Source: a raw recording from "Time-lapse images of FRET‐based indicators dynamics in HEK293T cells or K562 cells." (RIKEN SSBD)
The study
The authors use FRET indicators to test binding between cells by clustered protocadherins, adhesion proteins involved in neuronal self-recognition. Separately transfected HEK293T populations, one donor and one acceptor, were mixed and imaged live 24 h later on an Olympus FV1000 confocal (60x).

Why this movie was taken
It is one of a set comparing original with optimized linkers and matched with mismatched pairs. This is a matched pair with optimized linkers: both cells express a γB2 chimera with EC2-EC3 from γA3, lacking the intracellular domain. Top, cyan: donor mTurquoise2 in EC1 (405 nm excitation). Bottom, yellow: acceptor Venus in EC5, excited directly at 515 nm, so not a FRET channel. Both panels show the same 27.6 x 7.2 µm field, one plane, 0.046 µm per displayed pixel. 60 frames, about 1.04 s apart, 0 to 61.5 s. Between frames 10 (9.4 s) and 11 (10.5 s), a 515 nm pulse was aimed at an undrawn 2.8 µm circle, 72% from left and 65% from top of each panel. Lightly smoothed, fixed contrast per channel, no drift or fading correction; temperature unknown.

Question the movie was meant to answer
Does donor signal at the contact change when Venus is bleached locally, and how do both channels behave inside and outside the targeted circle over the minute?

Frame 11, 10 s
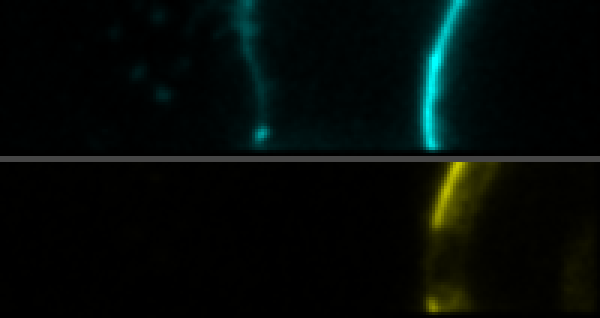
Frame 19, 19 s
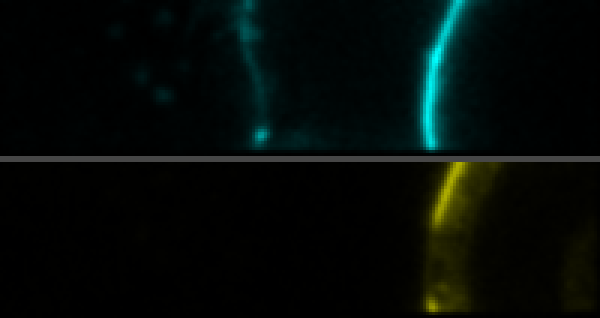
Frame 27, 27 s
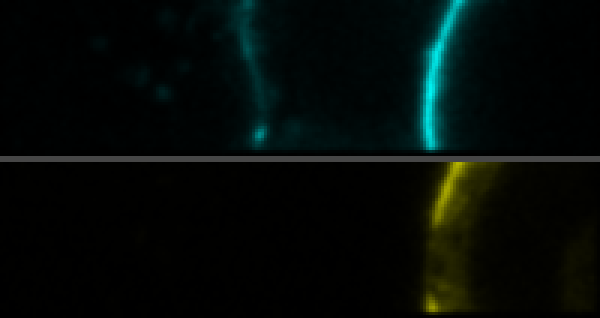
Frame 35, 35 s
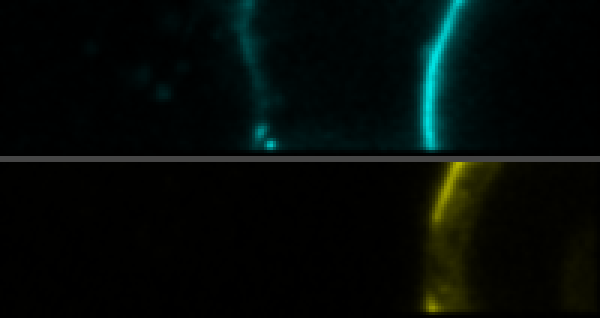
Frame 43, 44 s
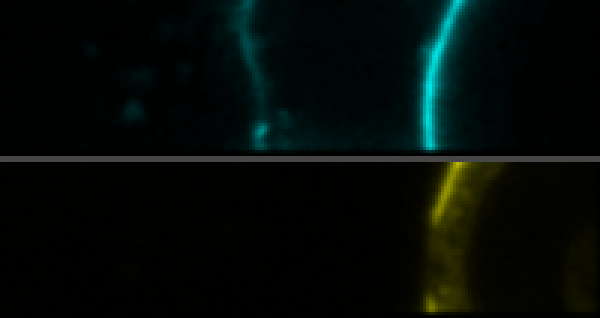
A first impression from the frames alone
Surface protocadherin without its intracellular domain is nearly immobile at the contact. Seen: the upper edge of the bleached surface Venus stays abrupt for about 51 s, the lower remnant stays put, and no distinct Venus line re-forms, while internal Venus beside it refills within seconds. Established: a freely diffusing membrane protein (about 0.1 µm²/s) would blur such an edge over a few micrometres in this time. Inference: most of the protein is held by extracellular or transmembrane interactions, since tethering through the intracellular domain is impossible. The notes report edges nearly as sharp at two mismatched contacts, so full trans matching is probably not required. Cis assembly, crowding, or weak trans binding through the shared γB2-derived EC1 and EC4 are candidates.

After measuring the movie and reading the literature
Tailless protocadherin barely moves at cell contacts
In six of six filmed cell contacts, a bleached patch of surface protocadherin lacking its inner tail kept sharp borders for about 50 seconds, including two contacts between mismatched cells, so something other than the tail or matched binding must slow it.

The tests that would identify the cause are missing: no clean contact-free bleach, no freely diffusing marker, no binding mutants, no calcium removal. What follows is a solid observation with an untested mechanism.

A protein free to drift in the membrane would turn a sharply bleached patch into a smooth gradient within seconds. Here the upper border has a sigma of about 0.5 µm after the pulse and 0.55-0.6 µm 50 s later. Computed diffusion of the first post-bleach profile would give 2.4 µm at 0.12 µm²/s and 0.8 µm at 0.003. On the haze-poor outer half of the membrane about 4% returns, while internal Venus beside it climbs from 16% to 60%. Unbleached membrane dims at its pre-pulse rate. A small outward creep of the edge coincides with a local donor dip and is probably membrane bending.

Borders stay sharp at 6 of 6 contacts, four matched and two mismatched. The cleanest is a matched γB2 contact with little internal haze, where 0.7% returns. Some numbers cut the other way. Four of 11 fitted edges widen by an amount equal to 0.003-0.005 µm²/s, and chimera 07 regains 25% in the hole. Those edges do not widen as that recovery would require, so I attribute it to internal haze. 'Nearly immobile' therefore means slower than about 0.005 µm²/s, not fixed.

The source paper reports no FRET for mismatched pairs, so matched binding is not needed in the two contacts examined. The first reader's proposed refutation, an equally sharp edge on contact-free membrane, could not be settled. A graded bleach holds on donor-poor branches in two movies, drains in a third, and is uninformative in a fourth.

The deletion excludes a tether through the tagged protein's own intracellular domain. I favour sideways assembly of the ectodomains, about 45% likely, because the related γB4 without its intracellular domain builds ordered zigzag arrays between HEK293T cells. Weak binding through shared domains, trapping in the cleft and crowding remain open. LI-cadherin moves at 0.12 µm²/s in contacts and tailless E-cadherin is mostly mobile, so the behaviour is not inevitable for cadherins.

The source used these movies for FRET. Its Fig 2d plots Venus in the bleached circle, so non-recovery is probably visible there, but no discussion of mobility was found in the text read. Smoothing and averaging could only broaden the edges. Given known arrays and known immobile cadherin contacts, this is a new case of a known kind.

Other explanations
1. Matched trans binding as sole cause: about 10%. For: FRET partner present at matched contacts. Against: 2 of 2 mismatched contacts also keep sharp edges.
2. Weak trans binding through shared EC1/EC4, or trapping in any close contact: about 20%. For: both proteins are brighter along the MISM10 contact; the chimera 07 donor-poor branch drains while contact edges hold. Against: nothing decisive; the only non-draining donor-poor branches (MISM05, γB2_09) are graded and could touch unlabelled cells.
3. Non-specific corralling, crowding or size exclusion of an overexpressed protein: about 20%. For: non-binding tailless E-cadherin still has a 31% immobile fraction. Against: that mutant is mostly mobile, unlike here.
4. Association with endogenous tailed protocadherins or other membrane proteins: a few per cent; overexpression should outnumber them (inference).
5. Artefact (photodamage, crosslinking, haze, drift, fading, smoothing): under 5%. Against: unbleached protein outside the circle does not blur inward; internal Venus moves into the same area; fading matches the pre-bleach rate; γB2_09 has little haze. Display smoothing (0.8 raw pixel), 5-frame averaging and sampling the brightest pixels across the membrane can widen an edge or add haze to the hole, but cannot keep a diffusing edge sharp. A single plane cannot show out-of-plane contacts.

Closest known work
NEAREST: PMC11830823 (opened). γB4 without its intracellular domain, in HEK293T cells, forms ordered zigzag arrays at contacts by electron tomography, dependent on EC5; low mobility would be expected. Left as new: a live measurement of how little a related tailless protein moves, and that two mismatched contacts look the same.
PMC3478510 (opened): LI-cadherin, short tail, HEK293/CHO contacts, same kind of bleach test; D 0.12 µm²/s in contacts, 0.42 outside. Opposite result. It quotes E-cadherin plaques as up to 90% immobile, or moving at 0.0007 µm²/s, so immobile cadherin contacts are already known.
PMC4728362 (opened): E-cadherin FRAP; loss of cis, trans or tail interaction lowers the immobile fraction to about 31%, and tailless protein recovers fast.
PMC8593154 (opened): source, see above.
PMC10544333 and PMC4660814 (opened by keyword): γ-protocadherin trafficking and cytoplasmic association; no bleaching-mobility data in the passages returned.
PMC8901172, PMC5106212 and PMC3847041: titles and abstract openings only. Fernàndez-Monreal 2009, cited by the source for intracellular-domain effects, was not available and may contain relevant data.

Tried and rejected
- Haze as the reason for a flat hole: rejected with the outer membrane half and γB2_09.
- Membrane dimming as outflow: rejected in the main movie, matches pre-bleach fading.
- MISM10 'donor-free' segment (5% recovery): withdrawn as a contact-free test. Donor there still averages 0.49 of its maximum, so it is the end of the contact.
- MISM10 right-edge fit (donor 0.04, D 0.0040 ± 0.0016): too dim and at the field edge. MISM05 cusp fit: step model fails, and simulated sigmas there do not rise steadily with D.
- Donor dequenching decay as a second readout: main-movie donor rises 10% in the hole, then converges with the surroundings. Partner exchange could do this, but so could acquisition fading of Venus and membrane movement; not used.
- The final literature search was refused (limit reached).

